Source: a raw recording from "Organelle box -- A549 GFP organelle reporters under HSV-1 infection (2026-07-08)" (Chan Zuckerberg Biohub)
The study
Live A549 human lung adenocarcinoma cells, each well carrying one GFP-tagged organelle marker, were left uninfected or infected with mCherry-tagged herpes simplex virus 1 (HSV-1) at MOI 3 and imaged on a spinning-disk confocal every 3 h. The collection follows organelles with and without infection.

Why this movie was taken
It is one uninfected control field (well D1) of the SEC61B set, which has 18 control and 32 infected fields; it was not chosen for any event. Four panels show the same field. Top left: GFP-SEC61B, endoplasmic reticulum marker, maximum projection that may not span the whole cell depth. Top right: label-free phase, one plane. Bottom left: virus mCherry channel, which would fill infected cells, one plane. Bottom right: Hoechst (DNA), one plane. Scale 0.351 µm per pixel. Seven frames, at 0, 3, 6, 9, 12, 15 and 18 h after virus was added to the infected wells. Cells can move, divide or detach unseen between frames. Contrast is fixed, fluorescence has gamma 0.7 and the brightest parts can saturate; bleaching, drift and focus are uncorrected. Fields of one well may overlap and are not independent replicates.

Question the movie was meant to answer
Without virus, do the endoplasmic reticulum signal, cell shape, nuclei and cell number change over 18 h, and if so how?

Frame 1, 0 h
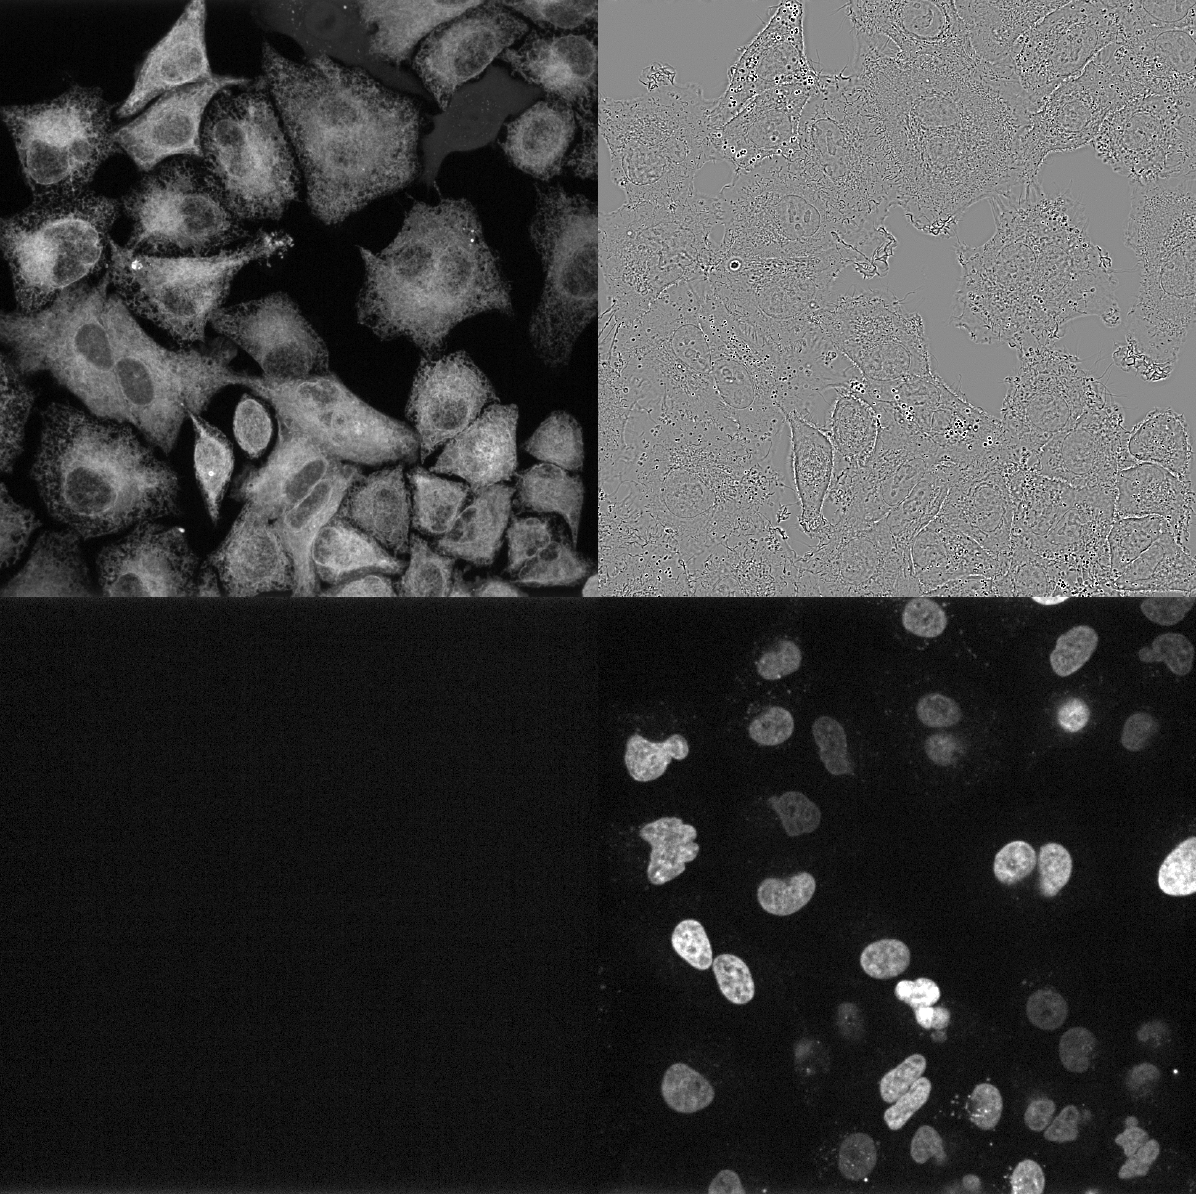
These A549 lung carcinoma cells carry GFP on SEC61B, a subunit of the translocon through which new proteins enter the endoplasmic reticulum (ER). The ER is one continuous membrane system: the nuclear envelope, dense perinuclear membrane, and tubules that kinesin, dynein and growing microtubules extend and rearrange. HSV-1 uses this system to make its glycoproteins and buds through the nuclear envelope, so this uninfected well sets the baseline for ER, shape, nuclei and cell number.

At 0 h the cells are adherent and spread, forming a nearly closed sheet with open substrate between some groups. SEC61B outlines nuclei and is dense around them, thinning into a lacy peripheral network in the flattest cells. Two cells near the upper edge carry very little SEC61B, so expression already varies without virus. mCherry is absent, as expected.

At least two cells, a large isolated one and a broad one in the upper sheet, contain two nuclei within one SEC61B-filled cytoplasm, probably from failed or unfinished cytokinesis. Other close pairs of nuclei may belong to touching cells whose border the projection hides. Some nuclei are lobed; one is bright and multilobed with a small, dim DNA body beside it, but its cell remains spread with organized ER, arguing against late apoptosis. Hoechst brightness varies with uptake, DNA content and focal plane. No clear mitotic figure is visible. One cell ends in a narrow, beaded process, possibly a retracting tail.

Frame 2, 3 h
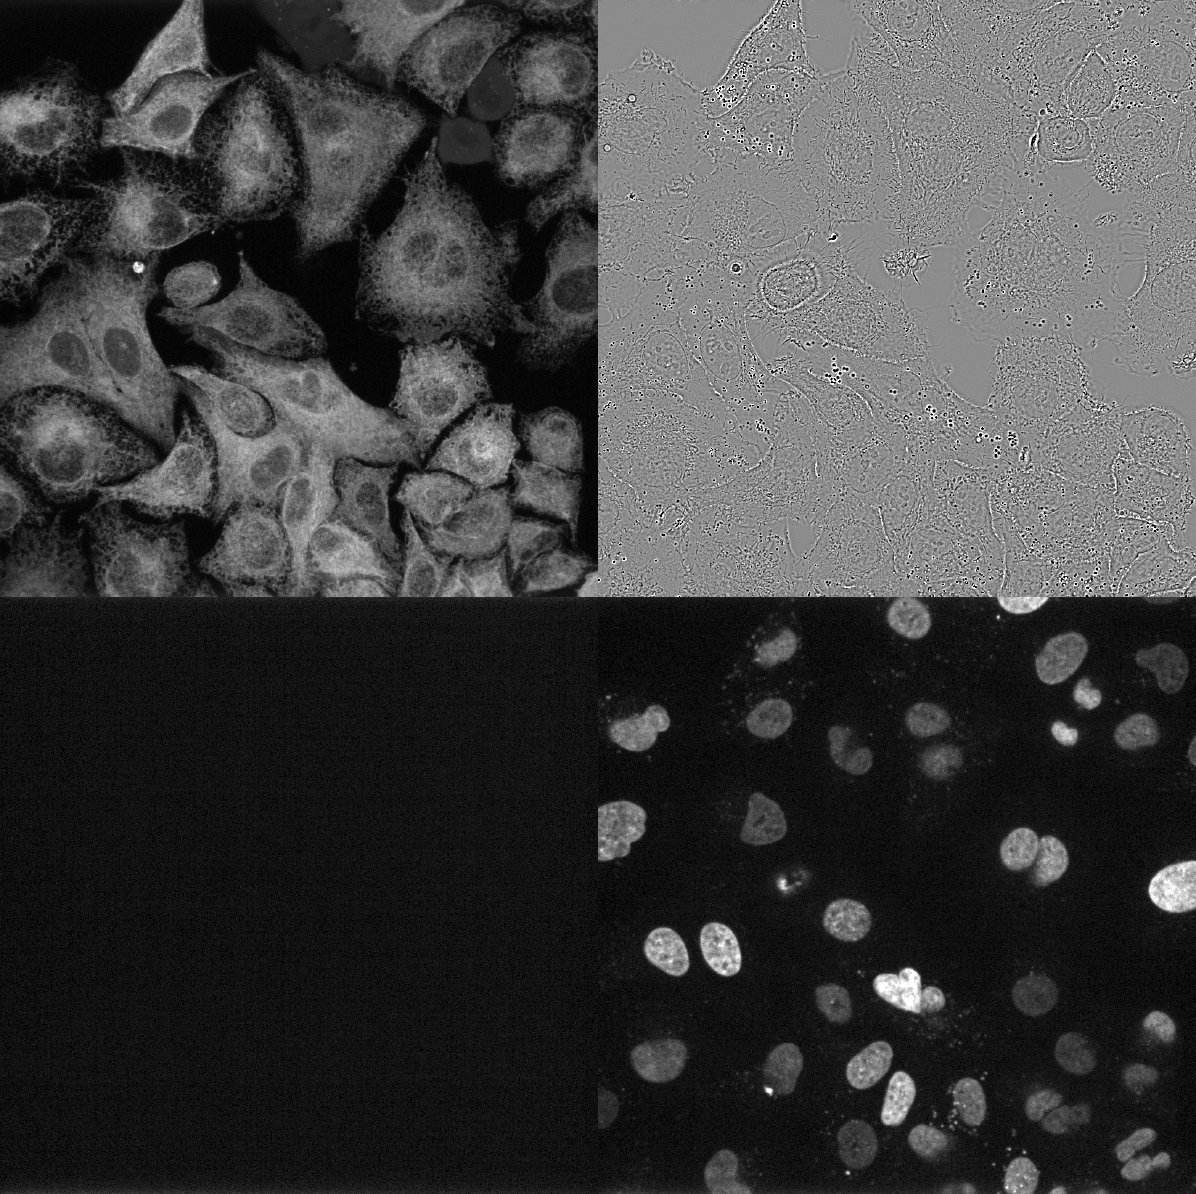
Without virus, the cells keep migrating and dividing. The SEC61B-poor cell with the bright, round nucleus has been replaced by two small neighbours with compact nuclei, both still SEC61B-poor, so it almost certainly divided and its daughters inherited low expression. The two small, thick cells lower in the sheet have flattened, probably newborn cells re-spreading as adhesions and actin rebuild; whether they are sisters is a guess.

The cell with the beaded process has apparently pulled in and rounded up. Its condensed, patchy DNA fits mitosis or early apoptosis, and one blurred plane cannot decide.

Elsewhere, the ER still surrounds nuclei and extends a lacy network into flat margins, without collapse. The bright multilobed nucleus persists in a spread cell, further weakening apoptosis there. A seam now runs between the paired nuclei on the left, and the parallel pair lower in the sheet has begun to part, so both are probably touching cells; the large isolated cell and the broad upper one still look binucleate. mCherry remains absent.

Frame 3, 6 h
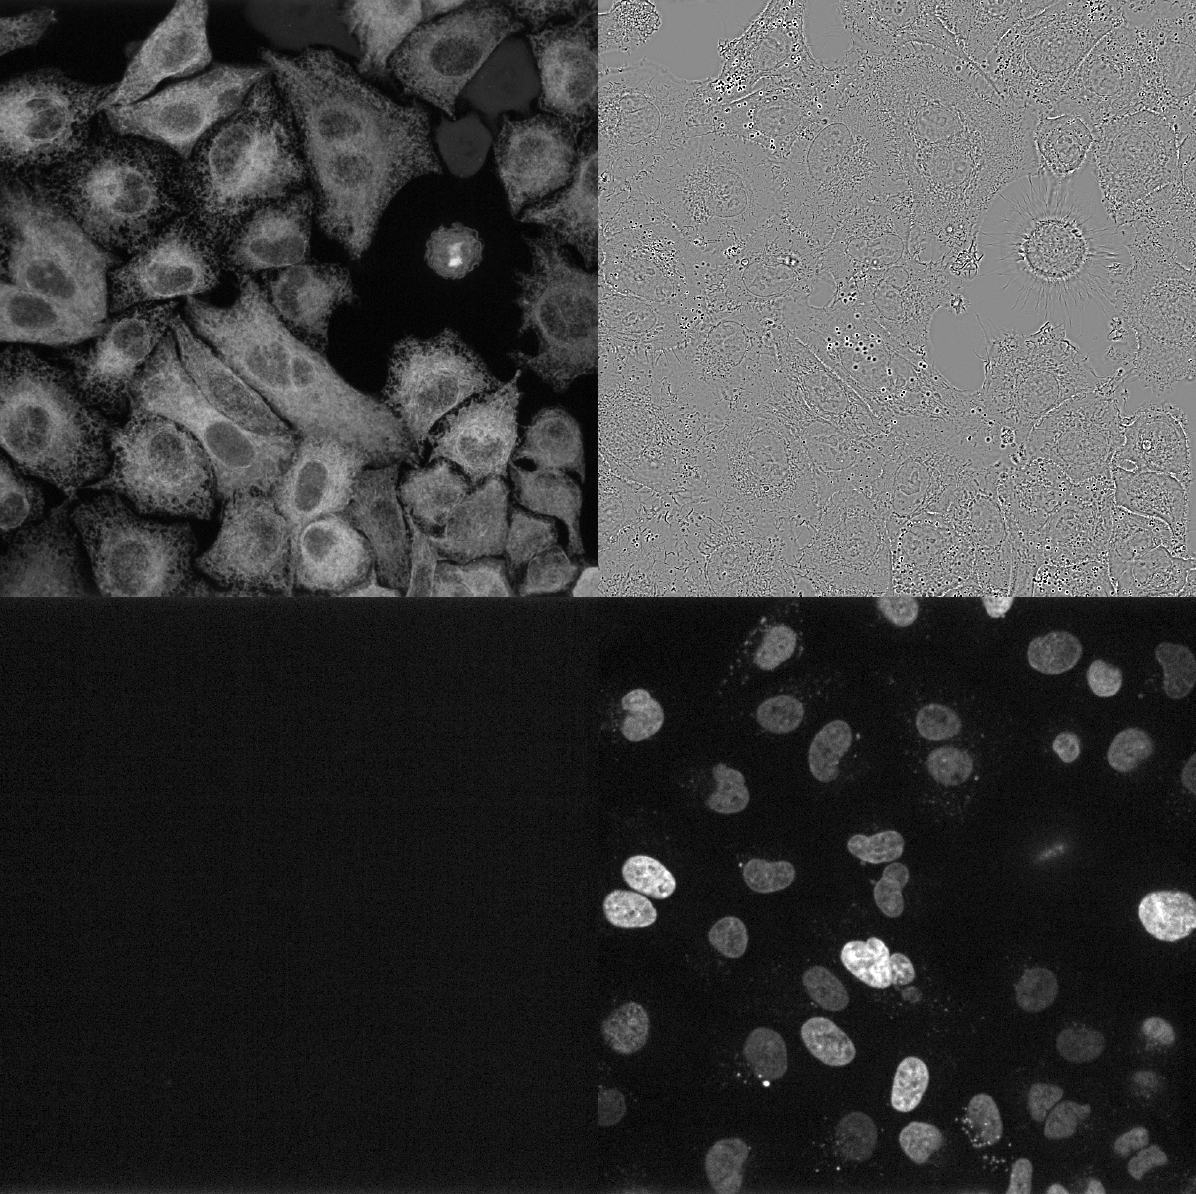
Without virus, the large isolated binucleate cell has entered mitosis. It has rounded up, leaving retraction fibres radiating across bare substrate, and its two nuclei have given way to one narrow bar of DNA, consistent with a metaphase plate seen edge-on and dim because it lies off the focal plane. Both chromosome sets have probably congressed onto one spindle. Its SEC61B is now compact, as mitotic ER gathers inside the rounded cell; the bright central patches are unexplained.

The ambiguous rounded cell is gone. Where it and one neighbour lay, four small cells with similar, partly lobed nuclei now sit, so both probably divided, though immigration remains possible. That makes mitosis likelier than apoptosis for the earlier condensed DNA.

The SEC61B-poor daughters' nuclei have enlarged, and one daughter has spread widely, fitting re-entry into interphase. Other cells keep dense perinuclear ER and lacy margins; mCherry remains absent. ER compaction and rounding therefore also occur in normal division.

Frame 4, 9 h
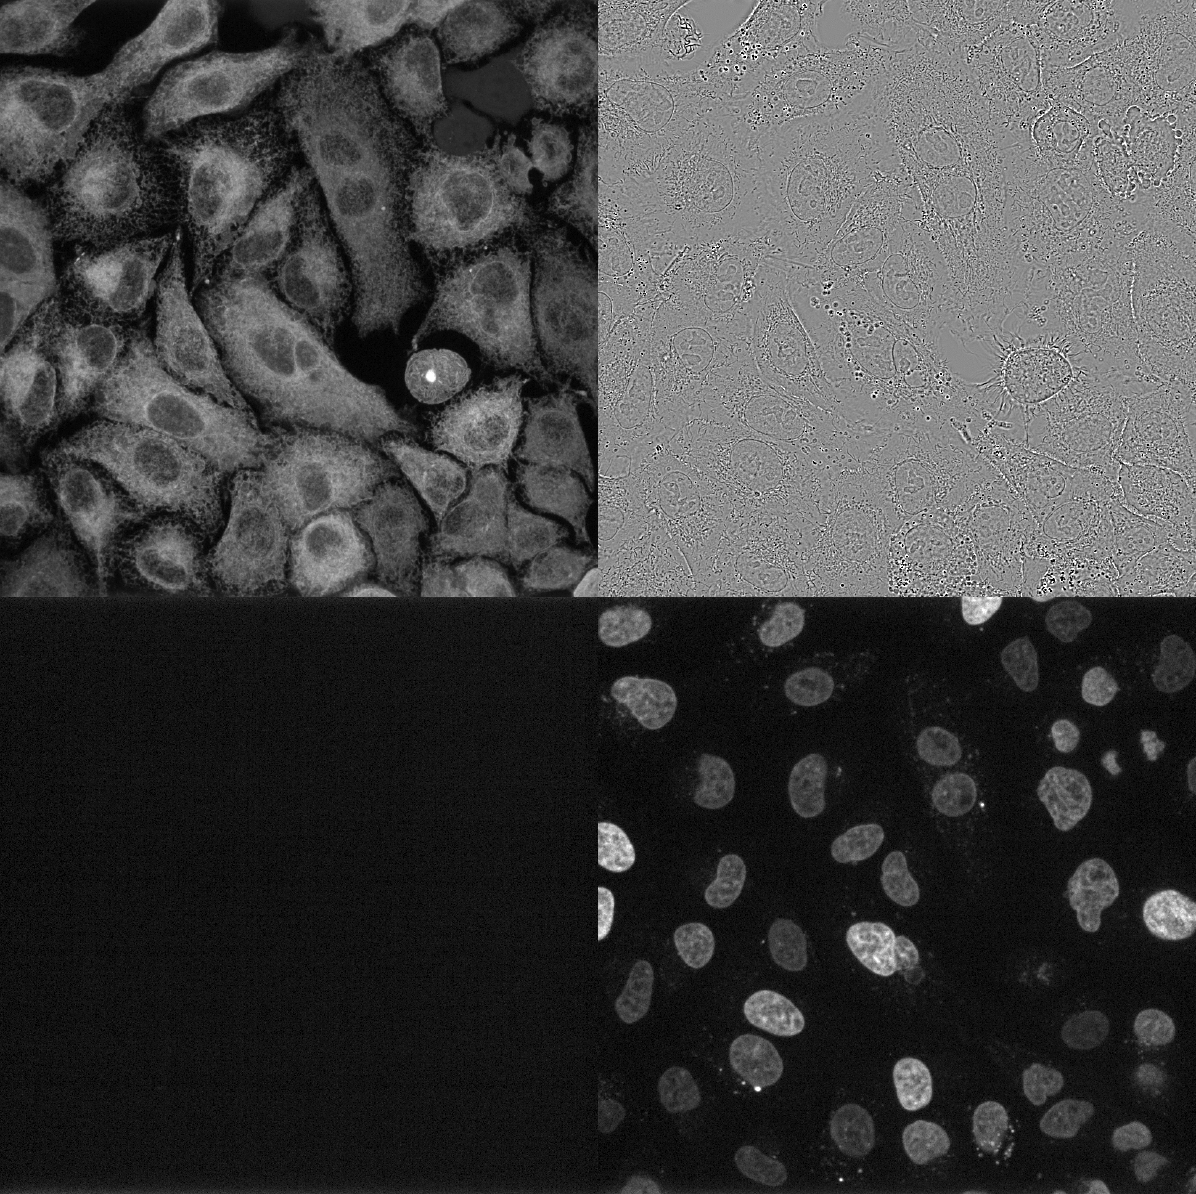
Without virus, division continues and the new cells close the gap in the sheet. The large mitotic cell has probably divided: two spread cells with unusually large, irregular nuclei now occupy its former clearing, as expected if a doubled genome was split between two daughters. Identity is inferred across the 3 h gap. The spread cell beside the clearing has probably rounded in turn, since a sphere with short retraction fibres now sits in its place, its faint, patchy DNA too far out of focus to stage. It too has a bright SEC61B spot, still unexplained.

In the upper right, one interphase cell has been replaced by two small, blebbing cells with compact nuclei, most likely sisters just after cytokinesis.

In the bright multilobed cell, SEC61B-marked envelope runs between the lobes, so it holds a main nucleus and at least one smaller separate nucleus. Interphase ER elsewhere remains perinuclear and lacy, and mCherry is absent.

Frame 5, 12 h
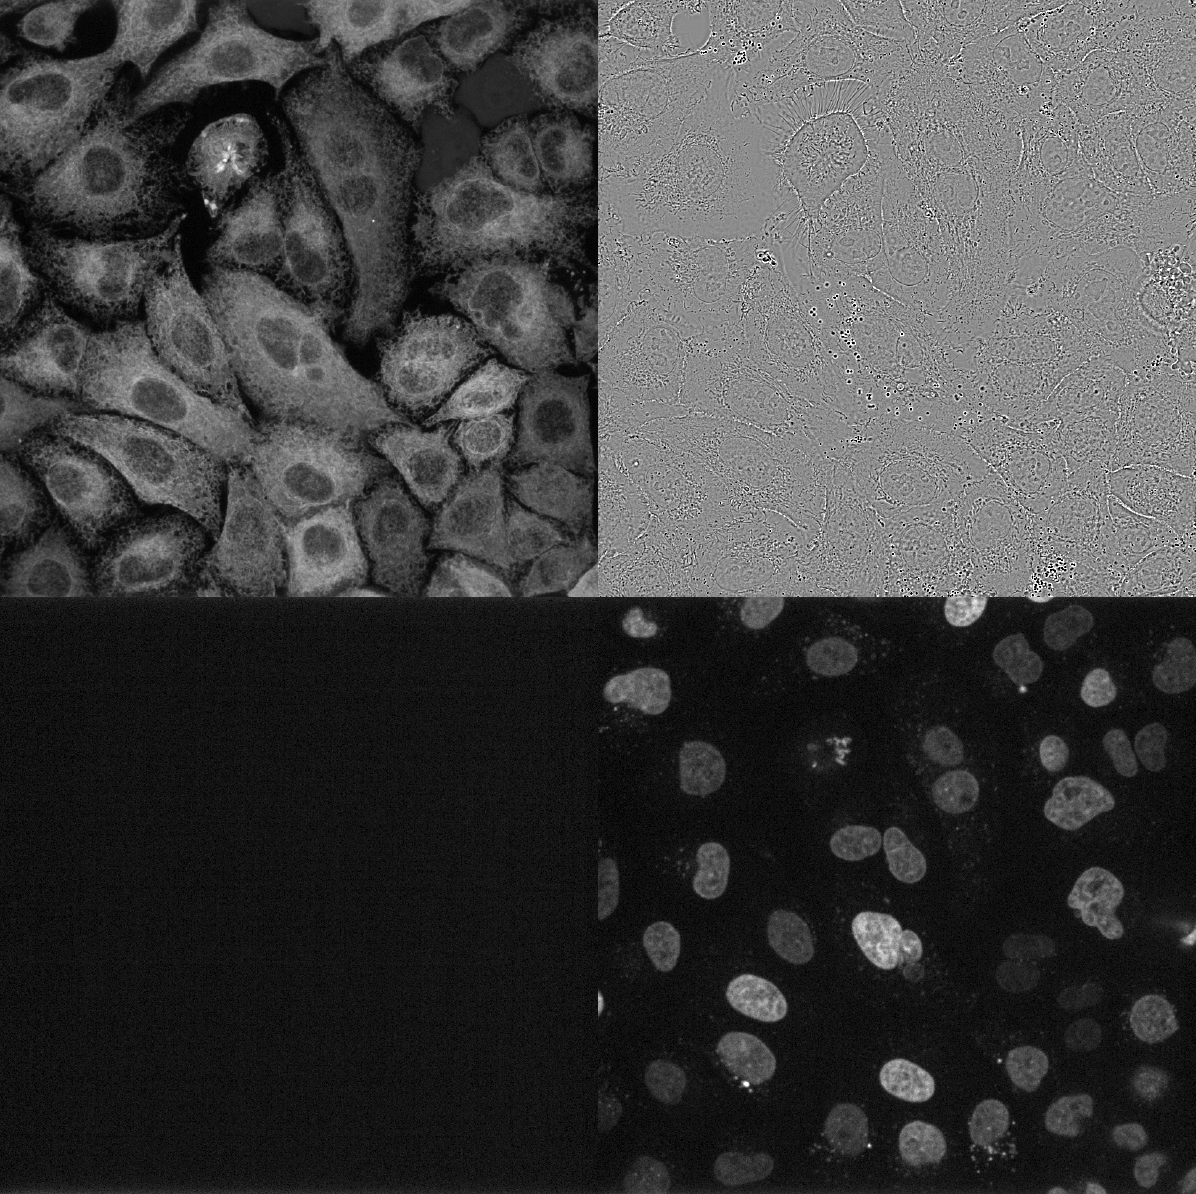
Without virus, one cell enters mitosis as others leave it. A spread cell in the upper sheet has rounded, leaving a fan of retraction fibres, and its nucleus has become irregular chromosome clumps, consistent with prometaphase. Its SEC61B forms bright streaks in the space between those clumps, the third rounded cell with such a focus. In other human cells the spindle sits in a zone largely free of ER, with membrane packed outside it [PMC9066052], so a central focus is not the ordinary arrangement; it may be membrane caught in or over the forming spindle, or clumped reporter.

The sphere seen at 9 h has probably exited mitosis: a re-spreading cell body now holds two dim nuclei with a SEC61B-bright seam between them, and the bright spot is gone. They may be abutting daughters or one binucleate cell. The cell below it has probably divided too, leaving two small neighbours.

The blebbing sisters have flattened and their nuclei enlarged, supporting recent cytokinesis. One presumed daughter of the large mitotic cell has a more lobulated nucleus, possibly from chromosome missegregation. At the right edge, the spread cell with a very large, bright nucleus has pulled in, leaving a thick, granular, blebbing body and a compact, smeared patch of bright DNA. That fits mitotic rounding or death, and the cut-off view cannot decide. mCherry remains absent.

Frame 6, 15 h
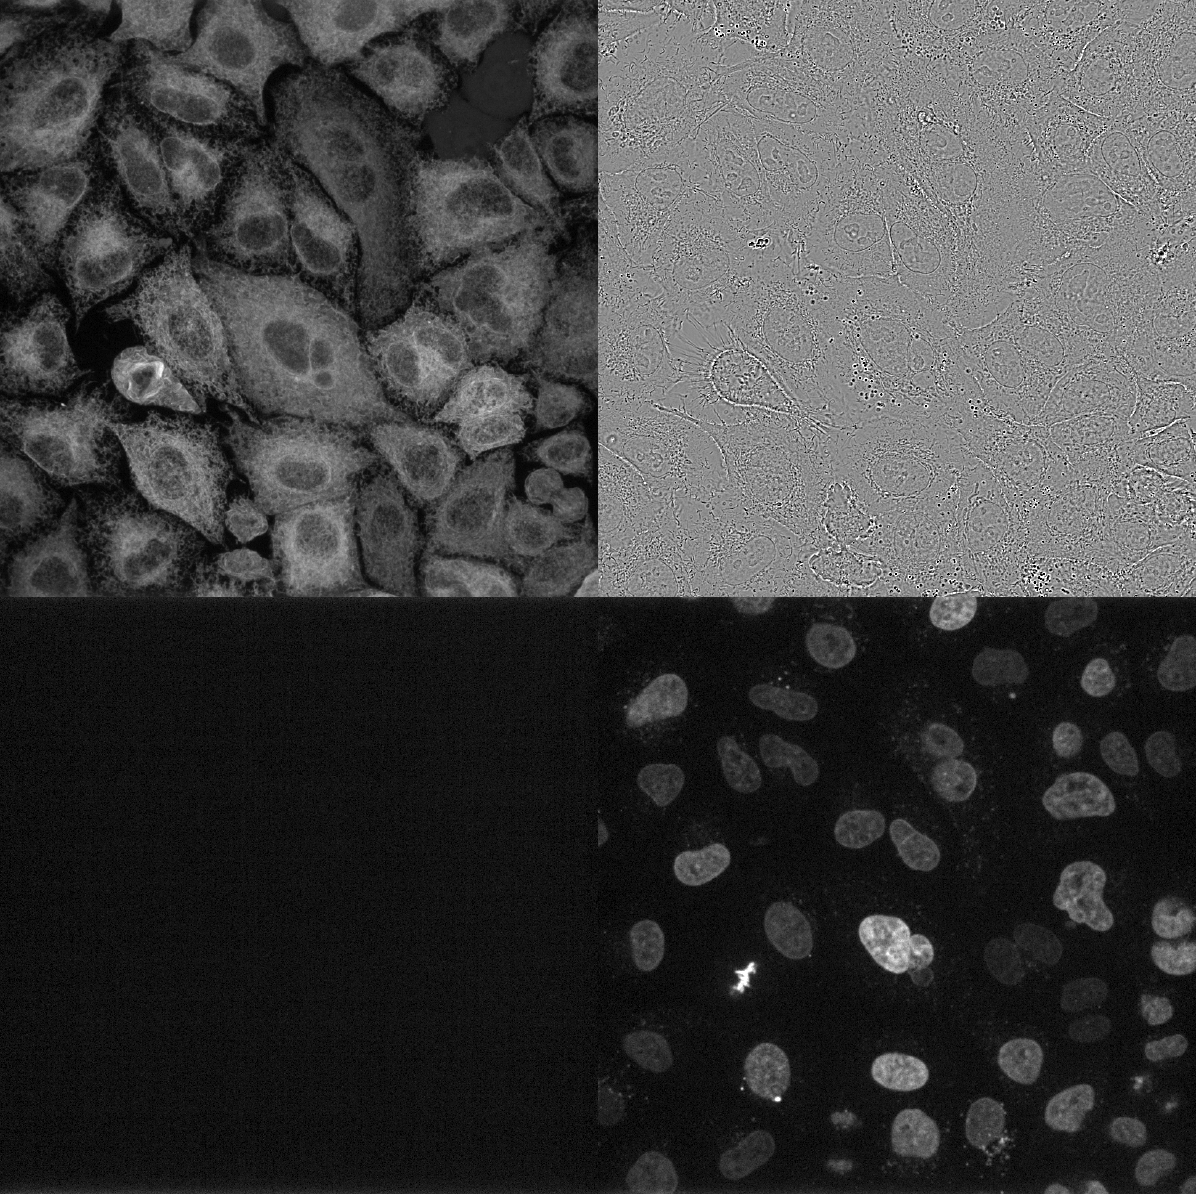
Without virus, the cells divide at several places at once. A spread cell on the left has rounded within 3 h and its chromosomes form a compact, jagged plate, probably near metaphase. Bright SEC61B membrane borders a darker central region that holds the plate, the arrangement expected when ER is packed outside the spindle, and unlike the central foci of the earlier rounded cells. Below, one interphase cell has given way to two ruffled bodies meeting at a narrow waist, each with compact DNA, consistent with late cytokinesis. Two cells near the right edge have likewise been replaced by pairs, one still rounded.

At the right edge itself, a flat cell region with ordinary ER now holds two intact, bright nuclei where the granular, blebbing body with smeared DNA lay. The cell with the very large nucleus has therefore probably divided its chromosomes rather than died; whether its cytoplasm also divided is unclear at the border.

The prometaphase cell has probably divided too. Three spread cells with elongated nuclei surround its former position, so one may have migrated in, or the division may have been multipolar.

The re-spread mitotic cell now has continuous SEC61B between its two nuclei, favouring a binucleate cell. Other interphase ER remains lacy, and mCherry is absent.

